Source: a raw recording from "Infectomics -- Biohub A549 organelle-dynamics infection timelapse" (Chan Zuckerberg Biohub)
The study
The archive collects live 3D timelapses of A549 human lung adenocarcinoma cells carrying fluorescent organelle reporters, uninfected or infected with Zika or dengue virus, on a combined label-free and light-sheet microscope (Mantis). With this marker, 8 uninfected fields (wells B1, B3) and 8 dengue fields (wells B2, C2) were filmed.

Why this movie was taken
It is one field of the dengue condition (MOI 5, well B2), not selected for what it shows, and it may be uneventful. Top panel: light-sheet fluorescence, green = SEC61B (endoplasmic reticulum). A viral sensor (magenta) is listed, but this well shows only background there, so its cells appear to lack it; no channel reports which cells are infected. Bottom panel: label-free phase of the same field, one plane. 125 frames, 10 min apart, from 4 h to 24.67 h after infection (taking the archive's 'hours post perturbation' as the first frame); 0.189 µm per pixel. Fluorescence is a projection that may not span the full cell depth, shown with fixed contrast and gamma 0.7; the brightest parts can saturate. Bleaching, drift and focus are uncorrected. Other fields of this well may overlap it.

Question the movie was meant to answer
Do the ER signal, cell shape and cell state change over this period after dengue virus was added, and if so how and when, compared with uninfected fields?

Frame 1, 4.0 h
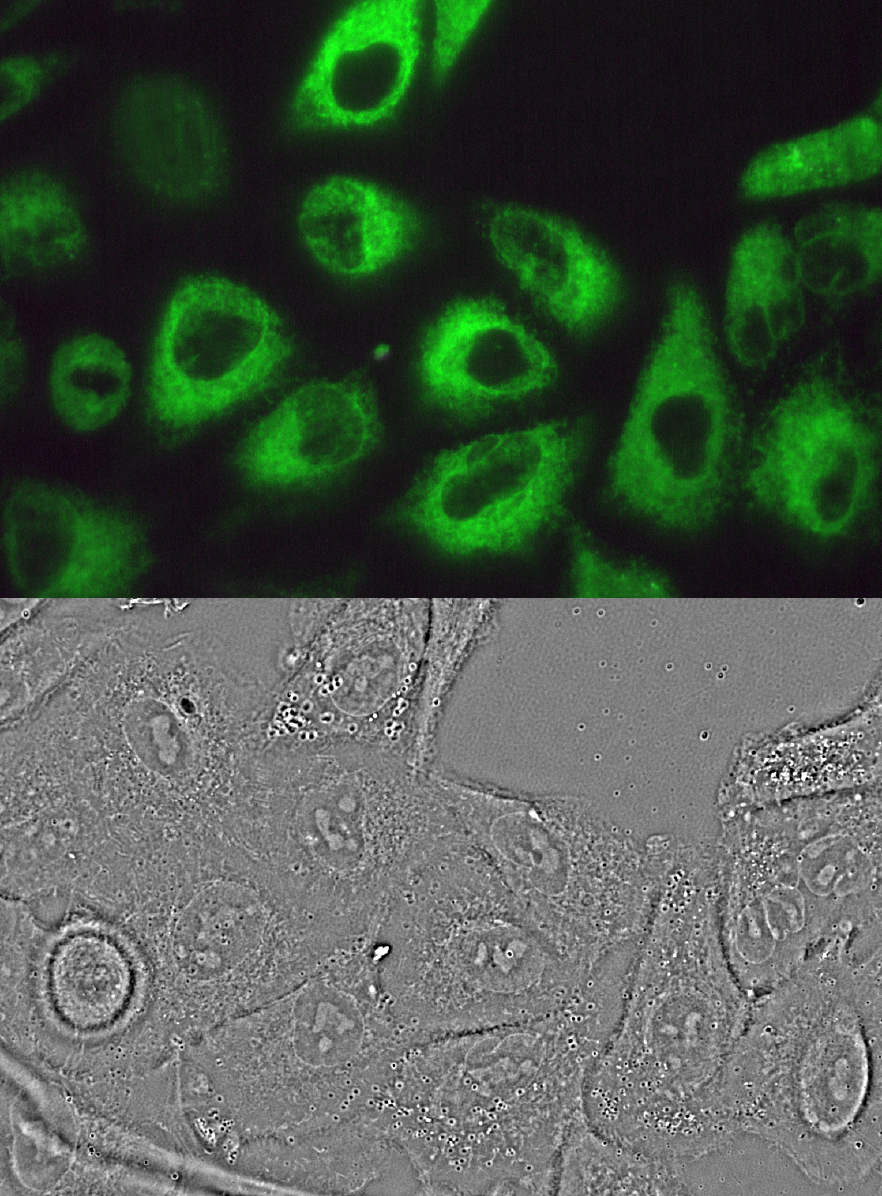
These A549 lung epithelial cells carry labelled SEC61B, a subunit of the translocon through which ribosomes thread new secretory and membrane proteins into the ER. The reporter therefore outlines the ER and the nuclear envelope continuous with it. Dengue depends on this organelle: in other work, its genome is translated into a polyprotein at ER membranes, which viral proteins then remodel into replication vesicles, and new particles bud into the lumen. The experiment asks whether that use becomes visible as changed ER signal, cell shape or survival.

At 4 h the cells look healthy. Most are spread in a nearly continuous sheet beside a cell-free gap, with smooth nuclei and prominent nucleoli in phase. Their ER is dense beside the nucleus, often heavier on one side, and thins into a fine network toward the periphery, while a sharp rim marks the nuclear envelope. Reporter level differs between neighbours, probably from uneven expression and cell height within the light sheet. One rounded cell is probably in mitosis, since its ER surrounds a central bar-shaped clearing where aligned chromosomes would lie. Several cells hold refractile granules, possibly lipid droplets or lysosome-related bodies. Nothing here identifies infected cells, and little viral remodelling is expected this early, so this is the baseline.

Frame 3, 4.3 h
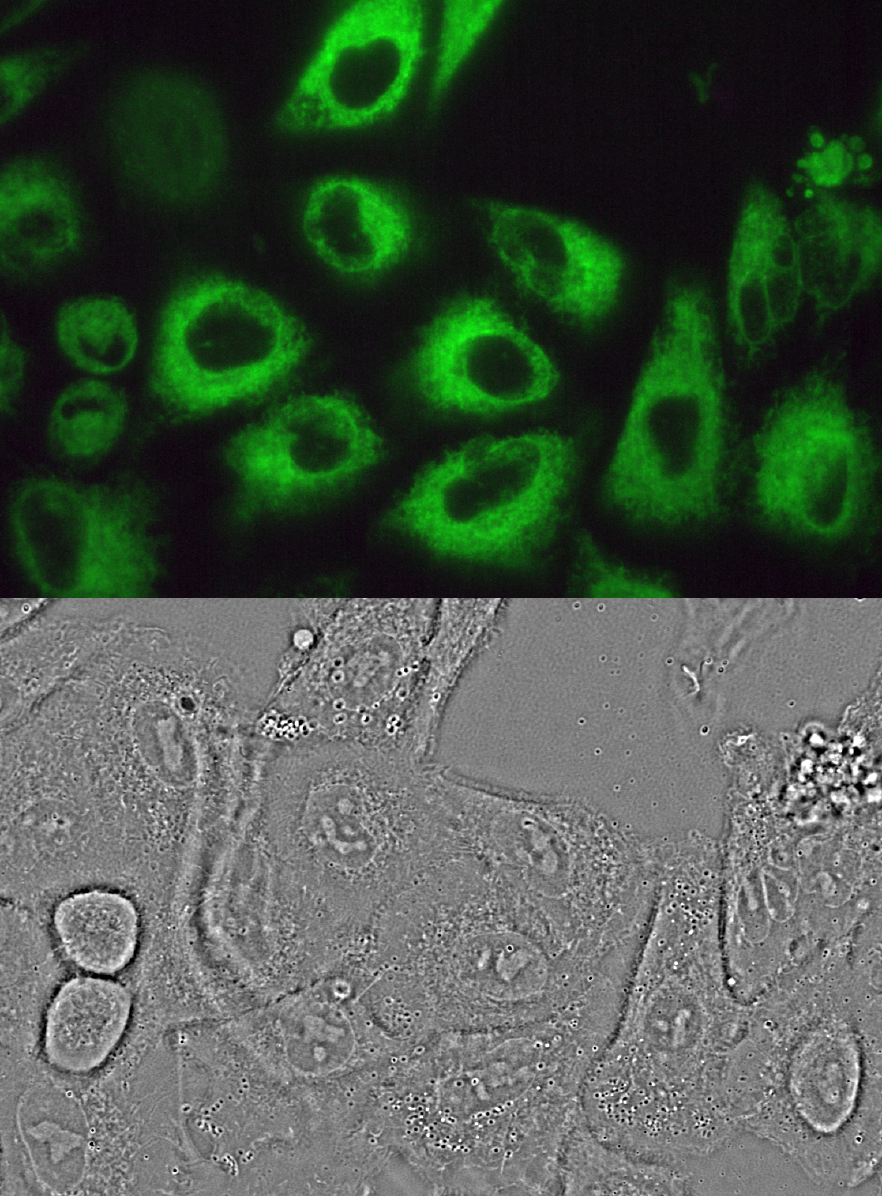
The mitotic call in the baseline note is confirmed: that rounded cell split within ten minutes into two daughters. They were first rough-surfaced, as a contractile cortex often blebs in late division, and by 4.3 h they are smooth, still round and touching. Each daughter received ER, and a compact ER-free clearing marks its presumed chromosome mass. The nuclear envelope is probably reforming around it from ER membrane, but a closed rim is not clearly resolved.

Over the same step, the elongated, granule-rich cell bordering the gap lost its spread shape and collapsed into a cluster of refractile blebs. SEC61B-bearing membrane now fills a shrunken body and surrounding round fragments. This fast rounding and blebbing suggests apoptosis, though no death marker is present. One death this early is weak evidence for dengue killing; prior stress or background death is as plausible. The other cells keep their perinuclear ER and peripheral network, with no consistent ER change.

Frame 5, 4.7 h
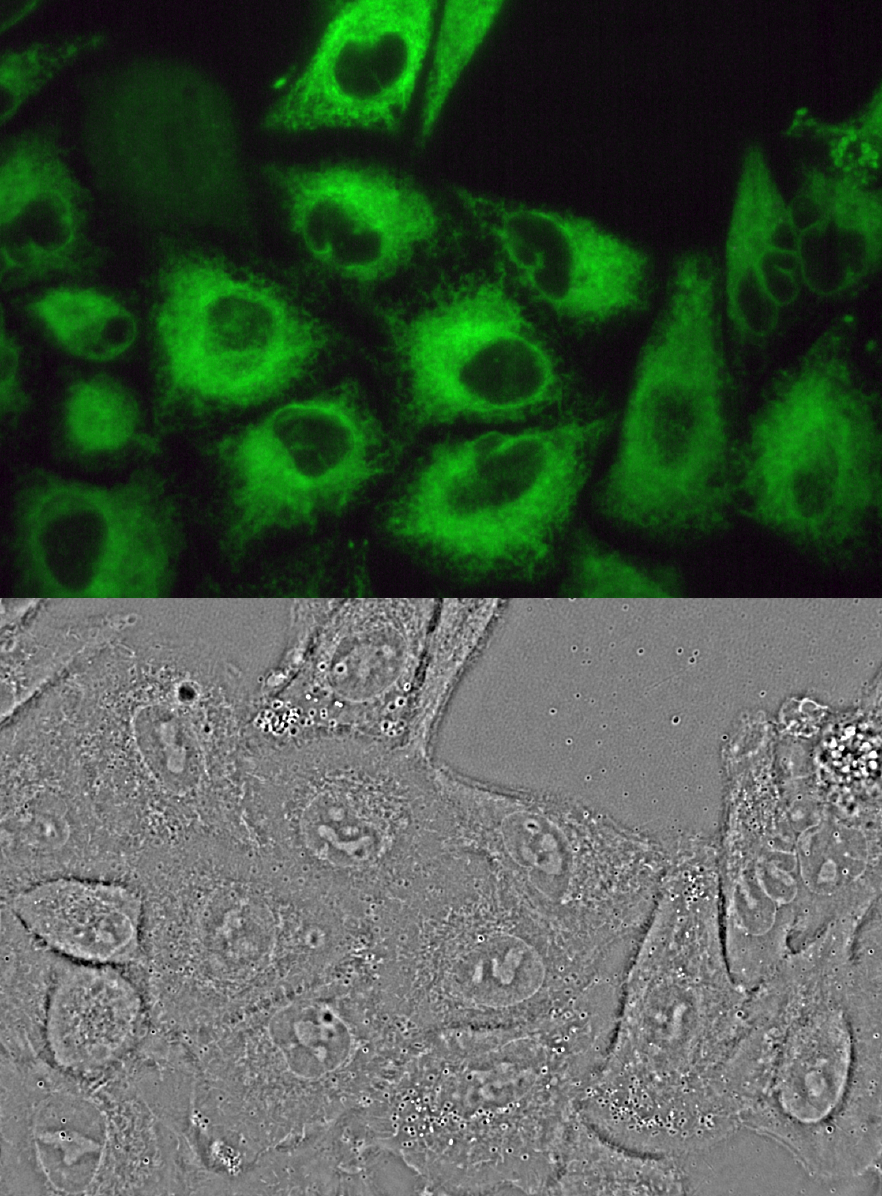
The two new daughter cells are leaving mitosis at different rates. The upper one began to flatten by 4.5 h and is now drawn out and tapered. Its crescent-shaped chromosome clearing has become a rounder nucleus with a continuous SEC61B rim, so ER membrane has probably largely closed around the chromatin. Its sister is still domed and only starting to spread, and its nucleus is no longer visible in the ER channel, probably because it lies outside the imaged depth.

The dying cell's loose blebs have drawn into a smaller, tighter refractile cluster with patchy ER remnants, which fits continuing apoptotic breakdown. Beside it, surviving cells contain several envelope-bounded nuclear compartments, already present at 4.3 h. This suggests lobed or multiple nuclei, probably from earlier faulty divisions.

Across the sheet, peripheral ER looks lacier and some nuclei look veiled. Because many cells changed together while phase outlines barely moved, a focus shift toward the substrate explains this better than viral ER remodelling.

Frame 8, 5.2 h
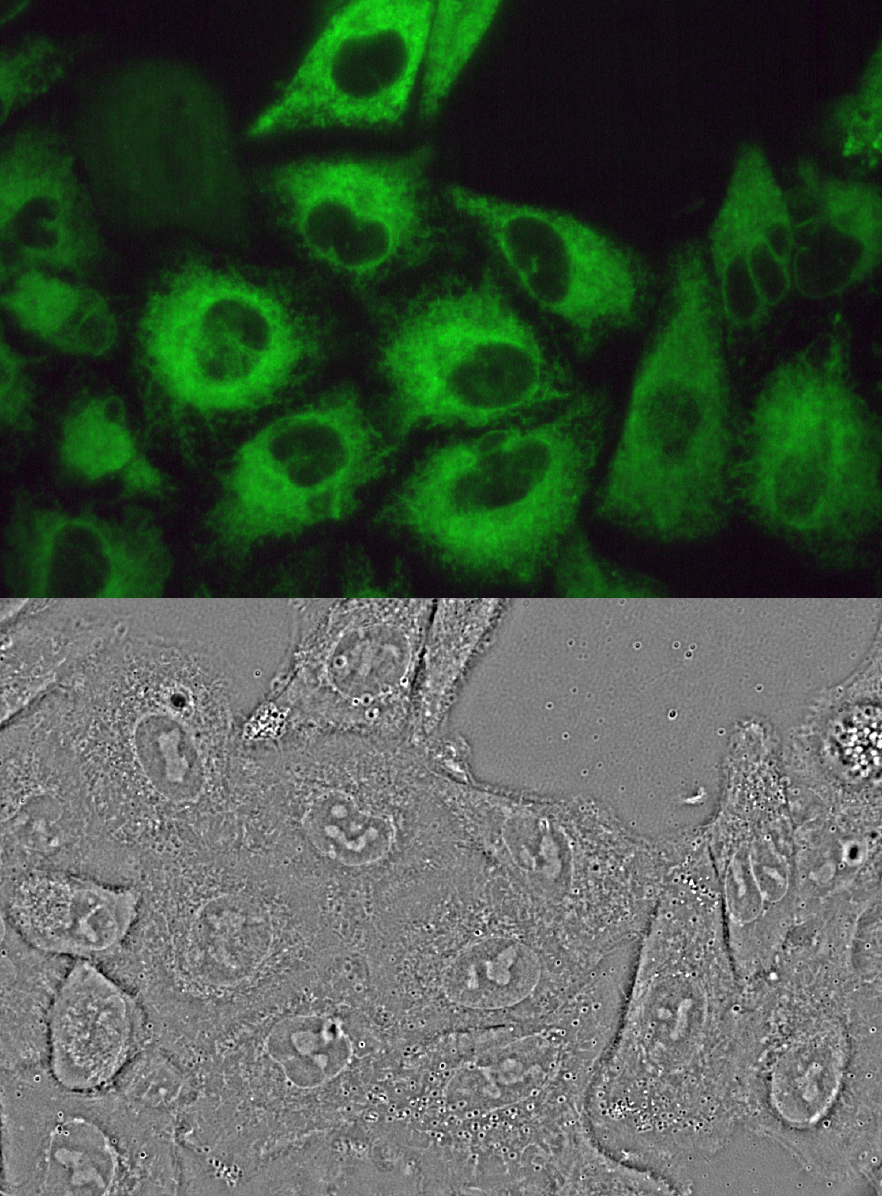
Both daughter cells are now rebuilding their interphase shape, with the lower one still behind. It pushed out an ER-filled process by 4.8 h, broadened by 5.0 h, and shows a small envelope-bounded compartment at 5.2 h. This may be the edge of its nucleus entering the imaged depth, or a separate small nucleus. Its sister's nucleus has enlarged and carries an internal SEC61B line, probably an envelope fold, as expected while chromatin decondenses.

At the gap, one bright cell has drawn its ER into a pointed tail and its granules have gathered there, suggesting ordinary traction or migration.

The presumed apoptotic cell remains a compact, refractile mass with patchy ER and is shifting out of view. A living neighbour is closing over its former place: a process carrying lacy ER appeared there by 4.7 h, and by 5.2 h a smooth cytoplasmic sheet surrounds the corpse. The spread margin probably belongs to that neighbour rather than to a recovering cell, since the corpse inside it has not re-spread.

Elsewhere, one veiled nucleus has cleared while its phase outline stayed similar, consistent with a changing optical section. No shared ER response points to dengue.

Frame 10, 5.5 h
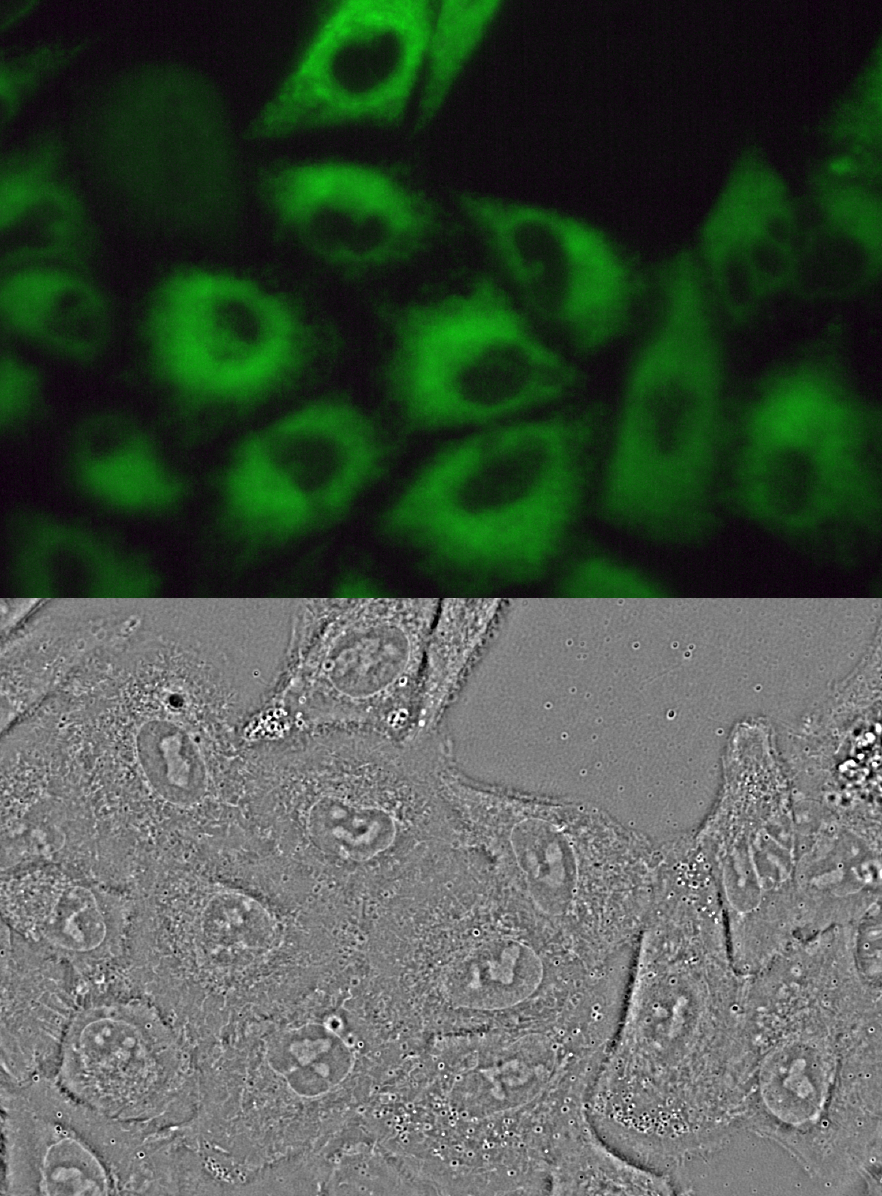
Both daughter cells have now rejoined the sheet as flattened interphase cells, about 1.3 h after they separated. The lower one did most of its catching up here: by 5.3 h it had spread from a compact, dark-edged body into a broad cell with short spikes around its margin, probably retraction fibres or filopodia making new adhesions. By 5.5 h phase shows a round nucleus with several small nucleoli, which suggests that nucleolar reassembly is under way. A broad ER-free area now matches this nucleus, so the small compartment seen at 5.2 h was more likely its edge than a separate nucleus. Its sister has also flattened, and its nucleoli are clear.

Envelope rims and peripheral ER tubules were still resolved at 5.3 h but blur in every cell at 5.5 h while phase stays sharp. This is light-sheet defocus, not ER collapse, and ER structure cannot be judged here.

The apoptotic corpse has not re-spread: its refractile bodies look coarser and clumped, and the thin margin beside them belongs to the neighbour that is filling the vacated space.

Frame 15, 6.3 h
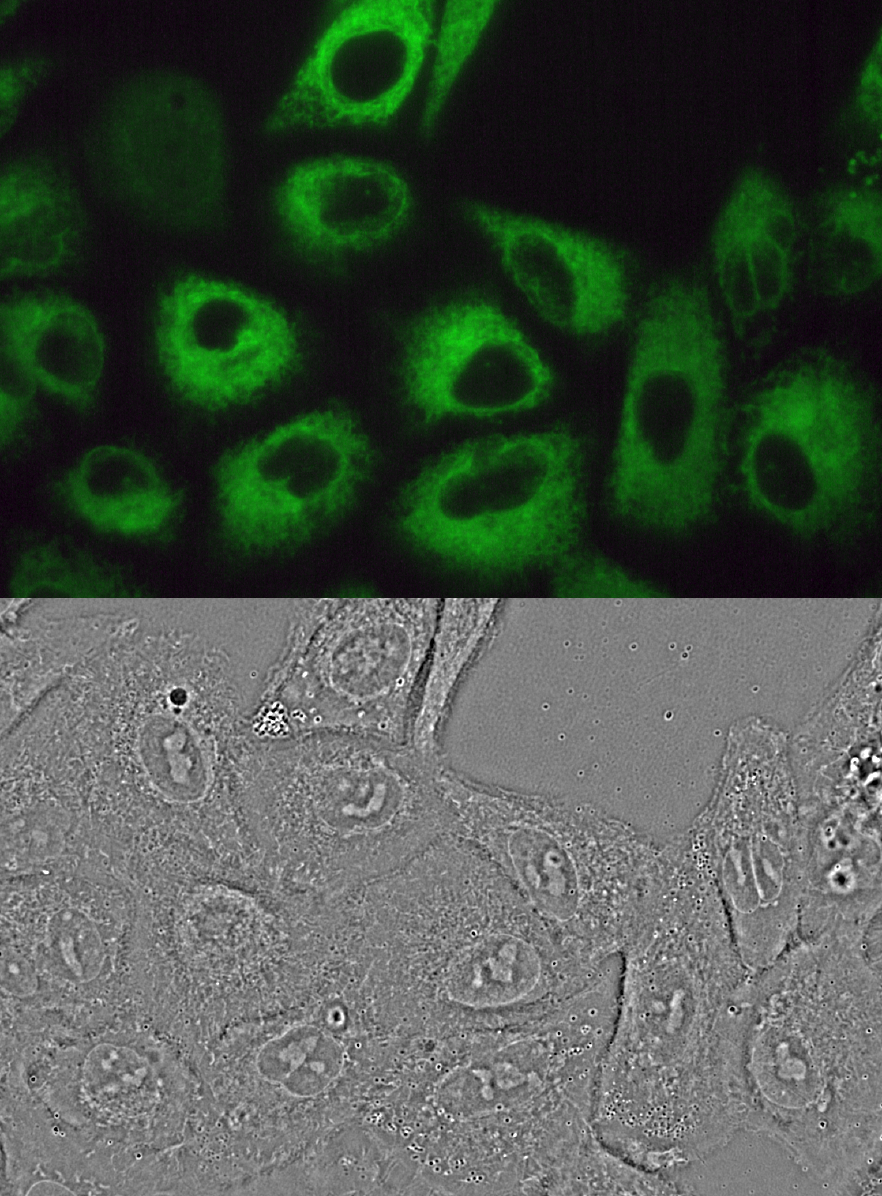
The ER persists as an intact network: sharp tubules and nuclear rims returned by 5.8 h, so the 5.5 h blur was indeed optical, and a second sheet-wide blur at 6.2 h had cleared ten minutes later. No sheet-wide ER change points to dengue.

One bright mid-sheet cell is reshaping around its nucleus. In phase, its envelope and nucleoli were clear at 5.5 h but became hidden within a granular ring from 5.8 h. A SEC61B-positive band crossed its nuclear clearing at 6.0 h, leaving a smaller clearing at 6.3 h. An envelope fold with organelles crowding around the nucleus would explain this. Early mitotic entry is possible, but the cell has not clearly rounded, and a shifted optical section could shrink the clearing.

The two daughters are flattening further: their dark, spiky margins have merged into the sheet, consistent with maturing adhesions.

The apoptotic cell beside the gap now carries its ER in scattered SEC61B-positive globules, as expected when a dying cell breaks up, and refractile bodies have appeared over the adjacent nucleus. Whether that neighbour is engulfing debris is unclear.

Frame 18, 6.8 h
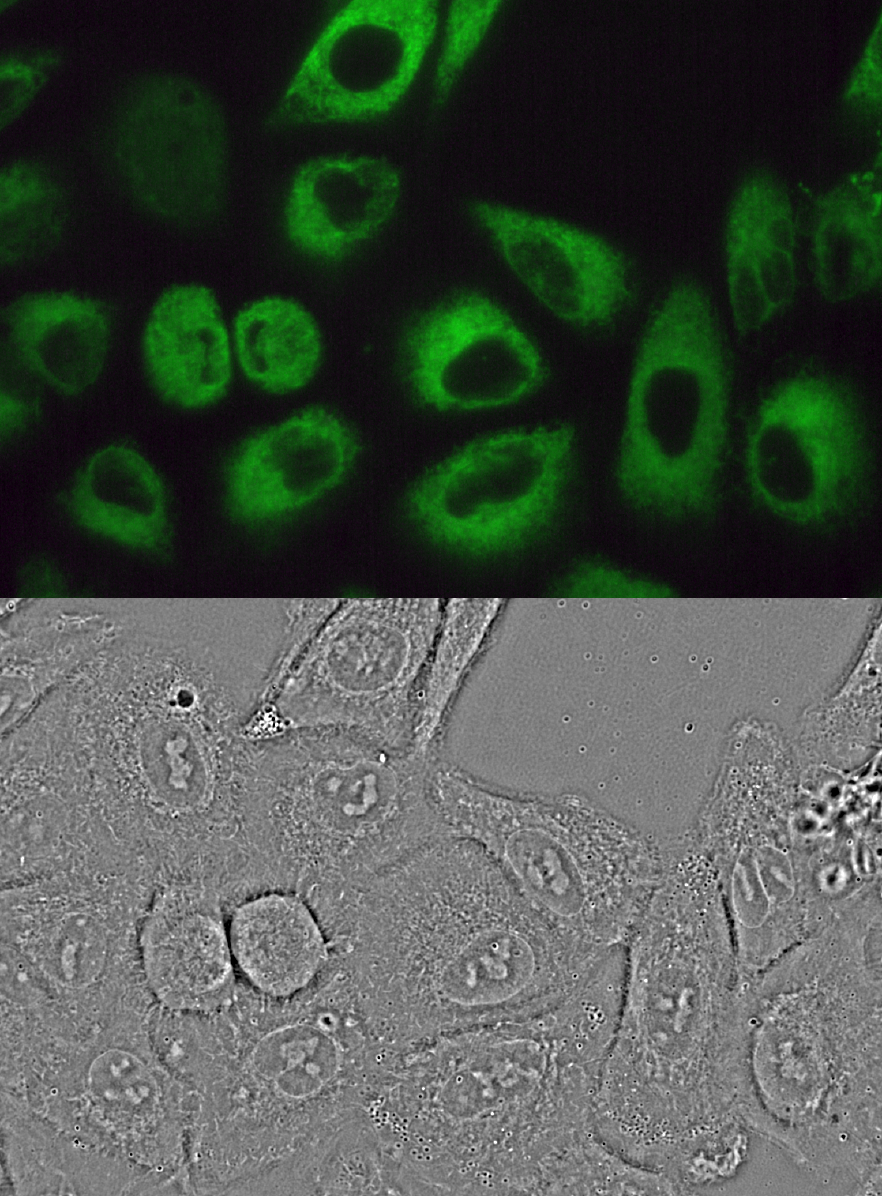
The bright mid-sheet cell was entering mitosis, so the tentative reading in the 6.3 h note is now confirmed. Between 6.3 and 6.5 h it rounded up, leaving fine radial strands that are probably retraction fibres still holding it to the substrate. Its smooth envelope rim gave way to an irregular clearing with SEC61B-positive strands inside, as expected when the envelope breaks down and its membrane joins the ER. By 6.7 h the ER formed a thick ring around a ragged clearing, presumably excluded by the chromosomes and spindle. By 6.8 h the cell had divided into two daughters, each with ER and a curved clearing beside the cleft, where the envelope is probably reforming. The left daughter is already flattening while the right remains domed. This second division shows that at least some cells still cycle after virus addition.

The neighbour at the gap is now overlain by more refractile bodies; engulfment is still unproven. Other cells keep their ER layout, with no dengue-specific change.

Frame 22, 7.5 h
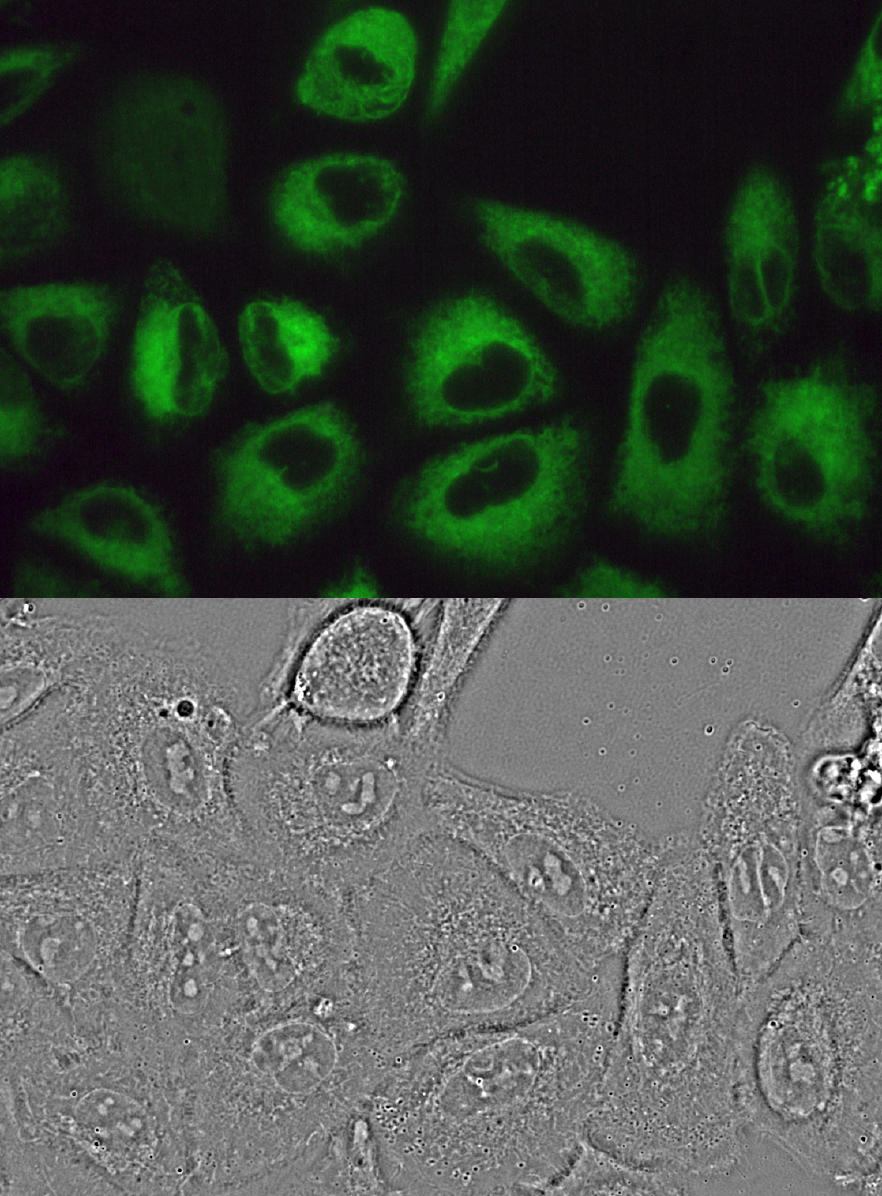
The mid-sheet daughters are completing mitotic exit while another cell enters mitosis. Both daughters had flattened by 7.0 h, including the right one that was still domed at 6.8 h. Their narrow chromosome clearings then widened into nuclei with SEC61B rims, consistent with envelope closure and chromatin decondensation. By 7.5 h phase shows nucleoli, and most ER lies on the side of each nucleus facing away from the sister.

The bright, tailed cell bordering the gap rounded abruptly between 7.2 and 7.3 h, leaving retraction fibres. SEC61B-positive strands crossed its nuclear clearing, and by 7.5 h curved ER membranes lie beside a smaller, irregular clearing. This suggests envelope breakdown in prometaphase; the absence of blebbing argues against death, but it has not divided yet.

The refractile debris has moved off the neighbour's nucleus, whose rim and nucleoli now look intact, weakening the engulfment idea. Fine SEC61B lines inside some nuclei probably mark envelope folds, perhaps revealed by focus. Nothing points specifically to dengue.

